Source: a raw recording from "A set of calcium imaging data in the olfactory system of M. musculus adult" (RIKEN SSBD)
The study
In vivo two-photon GCaMP imaging of the adult mouse olfactory system, from sensory neurons to mitral/tufted cells, comparing activity during nasal airflow and during odors at several dilutions.

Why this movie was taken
It is one trial of a concentration series with guaiacol and acetophenone; here guaiacol 1:900 (inferred from the file label). The living mouse is tracheotomized and artificially sniffed, one cycle per 0.6 s (inferred). GCaMP3, brighter when calcium rises, is in mitral/tufted cells; that the strip shows their dendrites in glomeruli is inferred. Both panels show the same 509 x 24 µm strip, 0.66 µm per pixel. Top: fluorescence, gray. Bottom: dF/F against the mean of 48-53 s; black no change, red +30%, yellow +80%, white +150% or more, blue -25%, cyan -50%. The 207 frames, 0.106 s apart, each average 3 scans and cover 48.0-69.8 s of a 73 s recording. Odor onset, about 55 s, is inferred; offset is unknown. The map is blurred by 4 µm and detector offset is not subtracted. Motion and bleaching are uncorrected, so shifts can mimic signal. The strip is narrow and a single plane.

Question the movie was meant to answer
Does fluorescence in this strip change around the inferred odor time, and if so where, when and in which direction?

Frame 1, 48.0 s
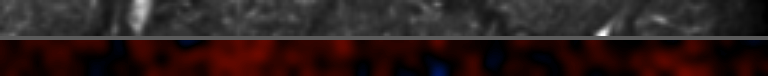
Mitral and tufted cells, the output neurons of the olfactory bulb, are resting here between odors, though probably not silent. Each sends an apical dendrite into a glomerulus, a ball of neuropil where axons of sensory neurons carrying one receptor type release glutamate onto it. Periglomerular and short-axon cells, unlabelled here, feed inhibition back onto those terminals and dendrites, so an odor can raise or lower output calcium. In other work, nasal airflow alone also drives sensory neurons mechanically, giving these cells a sniff-locked rhythm. Here the artificial sniff sets airflow independently of breathing, and guaiacol will test which glomeruli add to, or fall below, that airflow-driven activity.

GCaMP3 outlines finely textured neuropil, probably dendritic tufts, broken by darker gaps that may be vessels or borders between glomeruli. Two much brighter, elongated profiles are probably thick dendrites or strongly labelled cells. Calcium sits close to its pre-odor mean: most of the strip is weakly above it, well under +30% in most places, with small patches slightly below. No glomerulus-sized territory stands out strongly. This mild, widespread excess could be one phase of the sniff cycle, spontaneous activity, early bleaching or slight tissue movement; a single frame cannot separate these.

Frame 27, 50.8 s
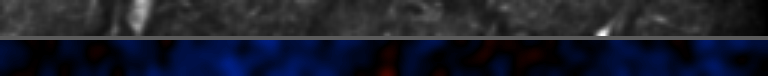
The mitral and tufted tufts are still in their pre-odor state, and their calcium rises and falls once per artificial sniff. Tufts at the far end, between the thick profile and mid-strip, and beyond the small bright profile brighten at 48.0, 48.6, 49.2, 49.8 and 50.4 s and dim in between, swinging about 5-10% either side of their mean; they are low again now. This 0.6 s spacing matches the sniff cycle, and the repeated return argues against bleaching as the cause of the initial excess. Airflow probably excites sensory neurons mechanically, the main origin of breathing-locked bulb activity in other work (PMC8007577), and calcium falls between sniffs.

The drive is uneven. Mid-strip tufts swing only about a third as much, and the 75 µm next to the small bright profile scarcely at all, as expected if glomeruli differ in airflow sensitivity. The tissue shifts sideways by no more than about 0.2 µm, with no clear sniff rhythm, so lateral movement is not making the swing; movement in depth cannot be excluded. Any guaiacol response must outlast or exceed this fluctuation.

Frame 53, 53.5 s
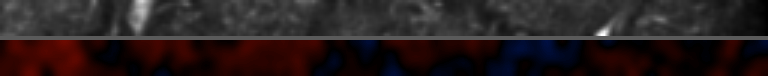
The mitral and tufted cells are still in their airflow-driven, pre-odor state. Calcium keeps rising once per sniff, at 51.0, 51.7, 52.3, 52.9 and 53.5 s, and dips in each gap, about 5-10% either side of the mean. Because every cycle is visible, this is a 0.6 s rhythm, as sniff-locked airflow drive predicts. The present high is one more of these, so guaiacol is not needed to explain it.

The rhythm differs between territories. Tufts at the far end and beside the thick profile swing most, while the neuropil bordering the small bright profile stays near baseline throughout. Tufts beyond that profile peak on average about 50 ms after those beside the thick profile, which suggests glomeruli with different airflow timing, as known from other work. A patch about 20 µm wide in mid-strip departs from the rhythm: it stays raised by 5-10% from 52.8 to 53.1 s, through a low elsewhere, then fades. That is probably brief spontaneous activity of a few local dendrites. The profiles stay in place, although slight movement in depth could still contribute.

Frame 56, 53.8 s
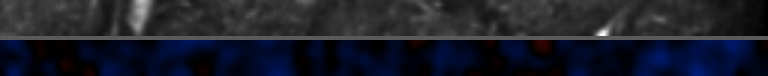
The mitral and tufted tufts are on the downstroke of an ordinary sniff cycle: calcium raised by about 5-8% at 53.5 s falls to slightly below its pre-odor mean within about 0.2 s and is still low at 53.8 s. Tufts between the thick profile and mid-strip reach baseline by 53.6 s, those at the far end one frame later, a difference too small in one cycle to assign to different glomerular timing.

Earlier cycles fell at the same rate, so each airflow volley is probably brief and calcium is cleared before the next. GCaMP3 is slow, with a decay time near 0.2 s in heart cells (PMC4630588), so the true calcium swing is likely sharper and larger than it looks. Slight movement in depth could add to the fall, but the profiles do not shift sideways measurably. This dip precedes the inferred odor onset and matches earlier lows, so it is not evidence of guaiacol suppression.

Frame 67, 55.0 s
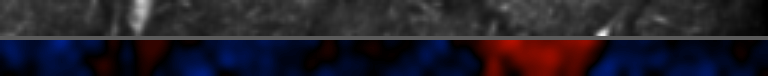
Guaiacol has probably begun to drive one glomerulus. Mitral/tufted dendrites across about 75 µm, a glomerulus-sized territory ending near the small, very bright profile, went from near baseline at 54.8 s to roughly 15% above it at 55.0 s, while most of the strip dipped below its mean. This rise fits the inferred odor onset. Its sharp borders, and a low phase elsewhere, argue against shared airflow drive or whole-strip movement. The likely cause is glutamate from sensory neurons whose common receptor binds guaiacol, depolarizing the tufts and admitting calcium. One frame cannot yet show that it lasts.

Until now these same tufts have barely followed the airflow rhythm, moving about 4% or less while others swung at 54.0 and 54.6 s, so weak airflow drive does not predict weak odor drive. It also makes the present rise stand out more: it exceeds anything this territory has done so far. The surrounding dip matches earlier lows of the sniff cycle, so it is not evidence of lateral inhibition.

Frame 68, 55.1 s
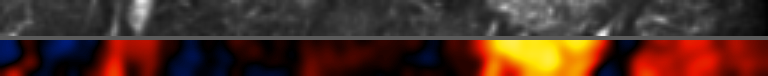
Guaiacol is now strongly driving the first glomerulus. In one 0.1 s frame its mitral/tufted tufts went from about 15% to roughly 75% above baseline, far beyond any earlier airflow swing. Fine dendritic texture brightened in place without an obvious sideways shift, so calcium entry explains this much better than movement. The steep rise probably reflects a synchronous volley from sensory neurons, amplified by dendritic excitation and spiking.

A second territory, beyond the small bright profile and reaching the strip's end, has risen from slightly below baseline to about 25%. Its airflow swings never passed about 10%, so odor drive is likely here too, one frame later. The narrow zone between the two stays near baseline, consistent with a border between glomeruli. Single processes join in. The thin process beside the thick profile jumps to about 25%, the thick profile to about 15%, and a fine branched process at the far end brightens along its length while the neuropil around it stays slightly low. These are probably dendrites of cells that receive guaiacol input elsewhere.

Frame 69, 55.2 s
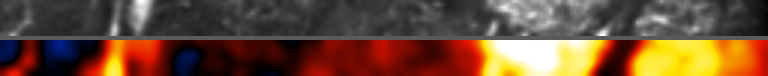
Guaiacol is now clearly driving two glomeruli. In the first, mitral/tufted tufts have climbed from about 75% to near or above 150% over baseline at their core. In the second, tufts went from about 25% to about 90%. The second repeats the first's climb about 0.1 s later. In another trial at a ninefold lower guaiacol dilution the lag is again one frame, so weaker binding is not the obvious reason; its sensory neurons may be reached later, or its circuit may respond more slowly. The narrow zone between them rises only about 10%, as expected if each glomerulus receives its own receptor's axons.

The thin process beside the thick bright profile has brightened by up to roughly 80% along its whole visible length, with no measurable sideways shift, so an odor-driven dendrite is likely. Mid-strip tufts rose about 15%, three times their airflow swing, so weak guaiacol drive reaches them too. Tufts at the far end instead stay slightly below baseline although a sniff-linked high was due. That is a first hint that odor suppresses the airflow response there.

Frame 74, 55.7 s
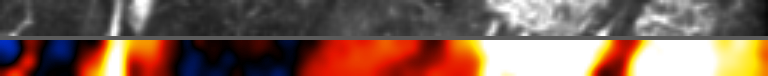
Guaiacol is now holding calcium high in both responding glomeruli. The first climbs through the whole interval and passes 150% across nearly all its tufts by about 55.4 s, where the map saturates, although raw fluorescence keeps rising. The second eased slightly near 100-110% from 55.3 to 55.5 s, then climbed past 150% across its core by 55.7 s. This second step comes about 0.6 s after its first, close to one sniff cycle, so a second inhalation probably delivered another volley on top of slowly decaying GCaMP3 signal.

Mid-strip tufts rose to about 30-40% and did not fall back between sniffs, as sustained guaiacol drive predicts. The thin process also climbed steadily to about 130-150% without moving sideways, the thick profile rose to about 40%, and the fine branched process at the far end stays bright. Neuropil around that branch lies about 5% below baseline with its sniff-linked rise nearly gone, while neuropil between the thick profile and mid-strip is near baseline with a weakened one. Odor-evoked lateral inhibition of airflow drive would explain this, but only one cycle has been seen.

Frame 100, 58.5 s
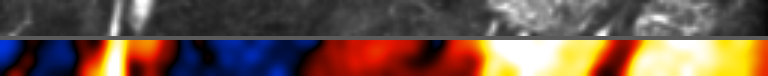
Guaiacol still holds calcium high in both glomeruli, and both are refilled at every sniff. Tufts brighten at about 56.4, 57.0, 57.6 and 58.2 s and dim between, in the first glomerulus as in the second, so each inhalation probably delivers a fresh volley and GCaMP3 dims only partly before the next. They differ in stamina. Peaks in the second hold steady, while the first loses about a fifth of its peak rise between 55.8 and 58.3 s in raw fluorescence, and on the side nearest the small bright profile falls to near 100% in the trough at 58.5 s. Bleaching should not spare the second, so receptor adaptation or growing presynaptic inhibition is more likely. Mid-strip tufts ease from about 35% to 25%.

Odor suppresses its neighbours. The airflow swing of far-end neuropil has almost vanished, and that of neuropil between the thick profile and mid-strip has shrunk by more than half while its mean sank to about -7%, with patches near -15%. Four other odor trials show the same loss of swing, so lateral inhibition is likelier than bleaching or chance drift in depth.

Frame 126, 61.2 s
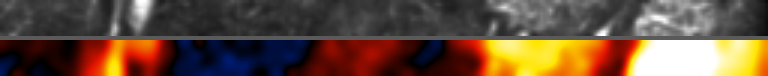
Guaiacol drive is now failing in most of the strip, with the second glomerulus the exception. Tufts of the first glomerulus were refilled at each sniff until 60.6 s, with slowly shrinking peaks, but at 61.2 s the expected refill is almost absent and they stay at about 80%. The thin process falls from above 110% at 60.7 s to about 65%, mid-strip tufts to about 15%, and the fine branch at the far end has nearly faded. The second glomerulus still dips at its usual phase, at 60.3 and 60.9 s, and recovers fully past 150% by 61.2 s.

So many responses failing at one sniff suggest that guaiacol itself is falling, leaving only the glomerulus most sensitive to what remains; adaptation confined to the first would not explain the others. Far-end neuropil supports this: flat and slightly below baseline through the odor, it rises to about 7% at 61.1 s, its first full airflow high since odor onset, as release from odor-evoked inhibition would predict. Neuropil between the thick profile and mid-strip remains a few percent below baseline. Bleaching cannot produce the recovery.

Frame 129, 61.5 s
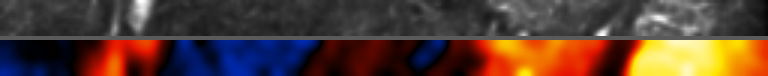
Mitral/tufted calcium is falling in every part of the strip together, which fits the low between two sniffs on top of weakening guaiacol drive. The second glomerulus slips from above 150% to roughly 110% over 0.3 s, at the cycle phase of its earlier dips. The first drops from about 80% to roughly 40-60%, and the thin process from about 65% to 40%. Without a new volley, dendritic calcium is probably being cleared while GCaMP3 dims with its usual lag. The first has now missed a refill, as expected if odor is leaving; for the second, only the next inhalation can tell this from an ordinary low.

Neuropil between the thick profile and mid-strip sinks to about -10%, with patches near -15%, so inhibition or its aftermath still seems to hold it down. Far-end neuropil slips just below baseline in an ordinary sniff-linked low. Having such a low after a full high means its airflow rhythm is back, which still fits release from odor-evoked inhibition. The bright profiles stay in place, though slight movement in depth remains possible.

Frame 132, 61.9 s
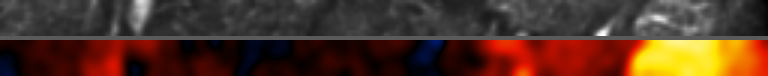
Guaiacol drive is probably collapsing in both glomeruli, because the expected refill did not come. At 61.7 s, when tufts of the second glomerulus should have climbed back above 150%, they only pause near 110%, then slide to about 90%: this inhalation carried little odor. The first falls to roughly 20-25% across most of its area and the thin process to about 23%. This smooth decline over several hundred milliseconds fits calcium clearance filtered by slow GCaMP3. Falling odor concentration now explains both losses, with the second glomerulus holding on for one sniff longer, as a more sensitive receptor would.

Neuropil between the thick profile and mid-strip moves the other way, rising from about -9% to just above baseline by 61.9 s. This is its first clear sniff-linked high since early in the odor period, and far-end neuropil rises to about 7% with it. Returning airflow drive as odor-evoked inhibition lifts is the simplest reading, and bleaching cannot explain the return. One cycle cannot yet show that the rhythm is restored, and movement in depth remains possible.

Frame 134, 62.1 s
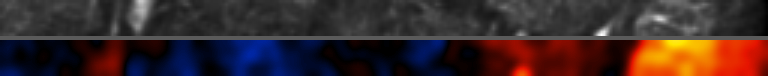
Guaiacol drive is still draining from both glomeruli, while the neuropil that recovered at 61.8 s is in the next low of the sniff cycle. Mitral/tufted tufts of the second glomerulus slide from about 90% to 60% above baseline in 0.2 s, and their outer side toward the strip's end falls to about 30%. The first and the thin process ease to roughly 13%. This smooth loss, with no new volley, probably reflects calcium clearance read through slow GCaMP3, so odor withdrawal remains the best explanation.

Neuropil between the thick profile and mid-strip falls from just above baseline to about -7%, and far-end tufts slip to about -1%. Both were low at 61.5 s, one 0.6 s cycle earlier. A high followed by a low at the right spacing means the airflow rhythm there has returned at nearly its pre-odor size, which fits waning odor-evoked inhibition. The thick profile, raised throughout the odor, has fallen slightly below its own baseline and is still dimming.

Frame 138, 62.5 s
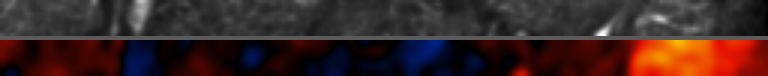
Airflow is driving another sniff-linked rise in the released neuropil, without the strong volley guaiacol evoked. Far-end tufts and neuropil between the thick profile and mid-strip climb from below baseline at 62.2 s to about 6-7% above it at 62.4 s, one 0.6 s cycle after their last high. In the latter each high since odor ended is larger than the one before, as expected if odor-evoked inhibition is lifting and airflow drive is returning. The thick profile, bright during the odor, hovers at about -6 to -7% through this rise, so it is undershooting after its own response; a similar post-odor dip follows its odor response in four other trials, which makes movement an unlikely cause.

Mitral/tufted tufts of the second glomerulus hold near 58% until 62.4 s, then ease to about 48%. A pause at the time of a sniff-linked high suggests that residual guaiacol or airflow briefly offset clearance. The first glomerulus is down to about 7%, with no refill. A mid-strip patch bordering it stays about 6-10% below baseline throughout, after weak excitation by the odor; lingering inhibition or drift in depth could explain that.

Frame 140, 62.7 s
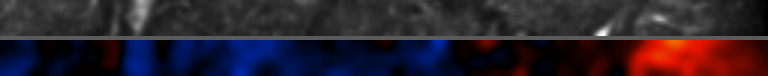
Mitral/tufted tufts across the strip are entering another sniff-linked low, and the second glomerulus resumes its loss of guaiacol-evoked calcium. Its core drops from about 48% to 28% above baseline, and its outer side from about 25% to 12%. This follows a near-plateau during the last high, so the decay is stepped. Simple slowing of calcium clearance no longer explains that pause well; a small airflow or residual odor volley probably held calcium up briefly.

Far-end tufts slip back to about -3%, and neuropil from the thick profile to mid-strip sinks to about -8%, while the thick profile reaches about -12%, its deepest undershoot so far. Lows at 61.5, 62.1 and 62.7 s fall one cycle apart, so these are troughs of the restored airflow rhythm rather than a new wave of inhibition. The first glomerulus is now almost at baseline, while the second remains clearly raised.

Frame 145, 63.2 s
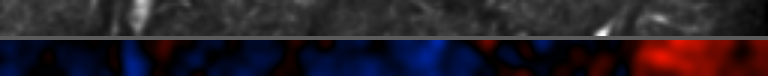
Airflow is still driving the mitral/tufted cells once per sniff, and the second glomerulus shows this rhythm on top of its decaying guaiacol response. Its tufts stop losing calcium from 62.7 s, brighten from about 28% to 34% in the core by 62.9-63.0 s, then drop to about 20%, and to 8% on the outer side, by 63.2 s. Passive clearance cannot produce even a small rise, so a weak volley is more likely. In another trial at ninefold greater dilution, this glomerulus drained to near baseline within about half a second, so residual guaiacol is a better candidate than airflow alone.

Far-end tufts and neuropil between the thick profile and mid-strip peak together near 63.0 s, at about 4% and 9%, one cycle after the previous high, and are back slightly below baseline at 63.2 s. Mid-strip neuropil bordering the first glomerulus stays near -9% throughout, and the first glomerulus remains near baseline. The thick profile follows the sniff slightly but on a lowered level of about -3 to -9%. A similar dip after its odor response in other trials suggests lasting inhibition or an after-effect of its own activity rather than drift or bleaching.

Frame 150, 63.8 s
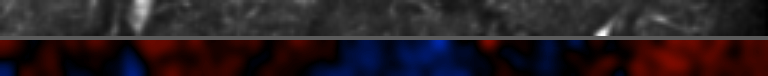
Airflow is driving another sniff-locked calcium rise in mitral/tufted tufts, while little of the guaiacol response remains. Far-end tufts and neuropil beyond the thick profile bottom out around 63.3 s and both reach about 9% above baseline at 63.6 s, one cycle after the 63.0 s high. The far end dims first, at 63.7 s, but across cycles neither leads consistently, so this does not show different airflow latencies.

The second glomerulus repeats its stepped decay: its core dips to about 14%, recovers to about 20% as its outer side rises from 8% to 14%, then falls to roughly 10% by 63.8 s. Residual odor calcium, still evident during the 63.3 s low, is now hard to separate from airflow drive. Mid-strip neuropil bordering the first glomerulus misses the rise, staying near -8 to -11%. Uniform bleaching cannot explain this beside brightening neighbours, and the same patch lies low after odor in four other trials, so lingering inhibition or an after-effect of its own excitation is likelier than local drift. The thick profile's inner edge has climbed back above baseline.

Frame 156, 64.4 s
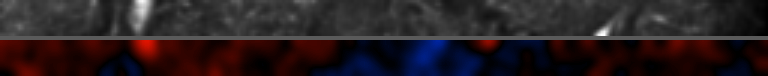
Airflow is driving another sniff-locked volley, stronger this time in one airflow-sensitive territory. Mitral/tufted neuropil extending about 100 µm from the thick profile toward mid-strip lies slightly below baseline at 63.9-64.0 s, then reaches about 16% above it at 64.2 s, one cycle after its last high and about twice its usual pre-odor peak. Having been suppressed during the odor, this territory now overshoots. Rebound from inhibition or raised excitability could explain that. The rise stops sharply at the neighbouring neuropil, which stays near -8%. That border suits glomeruli with different airflow sensitivity better than whole-strip movement, and the profiles do not move in step with the sniff.

The thick profile's inner half has also risen, to about 14%, while its outer edge stays in place, so it is brightening rather than shifting; calcium in it or in adjoining tufts probably increased. Far-end tufts rise together with the main territory at 64.1 s. The second glomerulus rises slightly to about 11%, then falls to roughly 4% with patches at baseline by 64.4 s: its guaiacol calcium is almost gone. The first stays at baseline.

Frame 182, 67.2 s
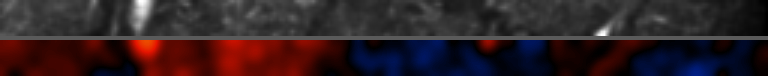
Guaiacol-evoked calcium has drained away, while airflow drives the territory running from the thick profile toward mid-strip more strongly than before the odor. Its mitral/tufted tufts peak at 64.8, 65.4, 66.0, 66.6 and 67.2 s, strongest at about 20% near 66.0 s, and return to near baseline in every gap. Pre-odor peaks were only 4-9%. A similar overshoot after odor appears in this territory in four other trials, so it probably reflects rebound from odor-evoked inhibition rather than drift. Far-end tufts also peak higher than before, about 10-13%, but are back to their earlier size by 66.6 s.

The second glomerulus keeps the airflow rhythm at about half its pre-odor size, on a baseline lowered by a few percent. Post-odor inhibition or sensory adaptation could mute it; a similar lowered baseline follows odor in the other trials. The first stays near baseline, and mid-strip neuropil beside it remains about 6-11% low. The thick profile's inner edge stays raised by 15-28%, pulsing with each sniff, while its outer edge does not move, so a slow calcium rise there or in adjoining tufts is likelier than sideways drift.

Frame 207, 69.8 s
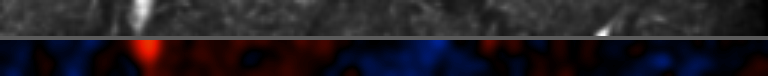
Airflow is still pacing mitral/tufted calcium, and the guaiacol response has not returned by the end of the movie. Tufts from the thick profile toward mid-strip rise to about 15% at every sniff, including 67.8, 68.4, 69.0 and 69.6 s, and fall to near baseline in each gap, so their strengthened airflow response has outlasted the odor by some eight seconds. At 68.5 s they are raised while far-end tufts are already near baseline; far-end highs are now only 3-6%, so the two territories clearly differ in how long the post-odor gain lasts.

The first glomerulus rises to only about 5% at 68.5-69.0 s. The second continues its weak sniff-linked swing between about -8% and baseline. Mid-strip neuropil beside the first stays about 4-8% low, and the thick profile's inner edge stays raised by about 15-25%. Because similar offsets follow odor in other trials, a lasting network after-effect, with inhibition in some glomeruli and rebound in others, is likelier than bleaching or chance drift, although movement in depth cannot be excluded in one plane.

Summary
Sensory neurons carrying one receptor type release glutamate onto mitral/tufted dendrites in a shared glomerulus, so airflow and odor become patterns of dendritic calcium. From 48.0 to 54.8 s calcium in several territories rose once per 0.6 s artificial sniff, about 5-10% either side of baseline. Tissue shifted sideways by no more than about 0.2 µm, so lateral movement did not cause this. At 55.0 s one glomerulus-sized territory rose, reaching about 75% at 55.1 s and over 150% soon after. A second followed about 0.1 s later. A thin process, the thick bright profile, a fine far-end branch and, weakly, mid-strip tufts also rose. Both glomeruli dipped and refilled at each sniff; the first slowly weakened while the second held. Meanwhile airflow swings nearly vanished at the far end and shrank by more than half beside the thick profile. At about 61.2 s most odor responses missed their refill and the far-end rhythm returned; the second glomerulus failed one sniff later. Both were near baseline by about 64.4 s. Airflow swings beside the thick profile then grew to about 15-20% per sniff, above their pre-odor size, until 69.8 s.

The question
Yes, in both directions. Fluorescence rises in two glomerulus-sized territories flanking the small bright profile, starting at 55.0-55.1 s, at the inferred odor onset, far above the earlier fluctuation and with dendritic texture brightening in place. The rises end between about 61.2 and 64.4 s. Decreases are smaller but repeatable: neuropil beside the thick profile averages about -7% late in the odor, and the sniff rhythm there and at the far end is damped from the first odor sniffs. The same damping appears in four other odor trials. Its recovery excludes bleaching, and its repetition makes chance drift unlikely. Without recorded odor timing or a blank trial, guaiacol itself cannot be proved the cause, and movement in depth locked to odor is not excluded.

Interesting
1. The first glomerulus responds a frame earlier but weakens sooner and drops out one sniff before the second. The 0.1 s lag is unchanged at 1:8100, where both respond almost as strongly, while the second's slow tail largely disappears there. The second may therefore be the more sensitive and be held up by residual guaiacol, while the first adapts. Lower dilutions, recorded odor concentration, and calcium imaging in sensory terminals with GABA-B receptors blocked would test this.

2. Neuropil beside the thick profile loses most of its airflow swing during odor and overshoots afterwards, 1.3 to 1.7 times its pre-odor swing in all five trials examined. Odor-evoked lateral inhibition followed by rebound is likely, its site unknown; in other work strong lateral inhibition came from only about 5% of surrounding glomeruli (PMC6367436). Blank trials, a calcium-insensitive red marker and local GABA-A block would test it.

3. The thin process climbs to about 130-150% by 55.7 s, some 250 µm from the first glomerulus, beside neuropil that stays low. It responds as strongly at 1:8100 and more weakly to acetophenone. It may be a dendrite of a cell whose own glomerulus, outside this strip, binds guaiacol. Odor drive is likely, its identity a guess. Volumetric imaging with single-cell tracing could find its glomerulus.

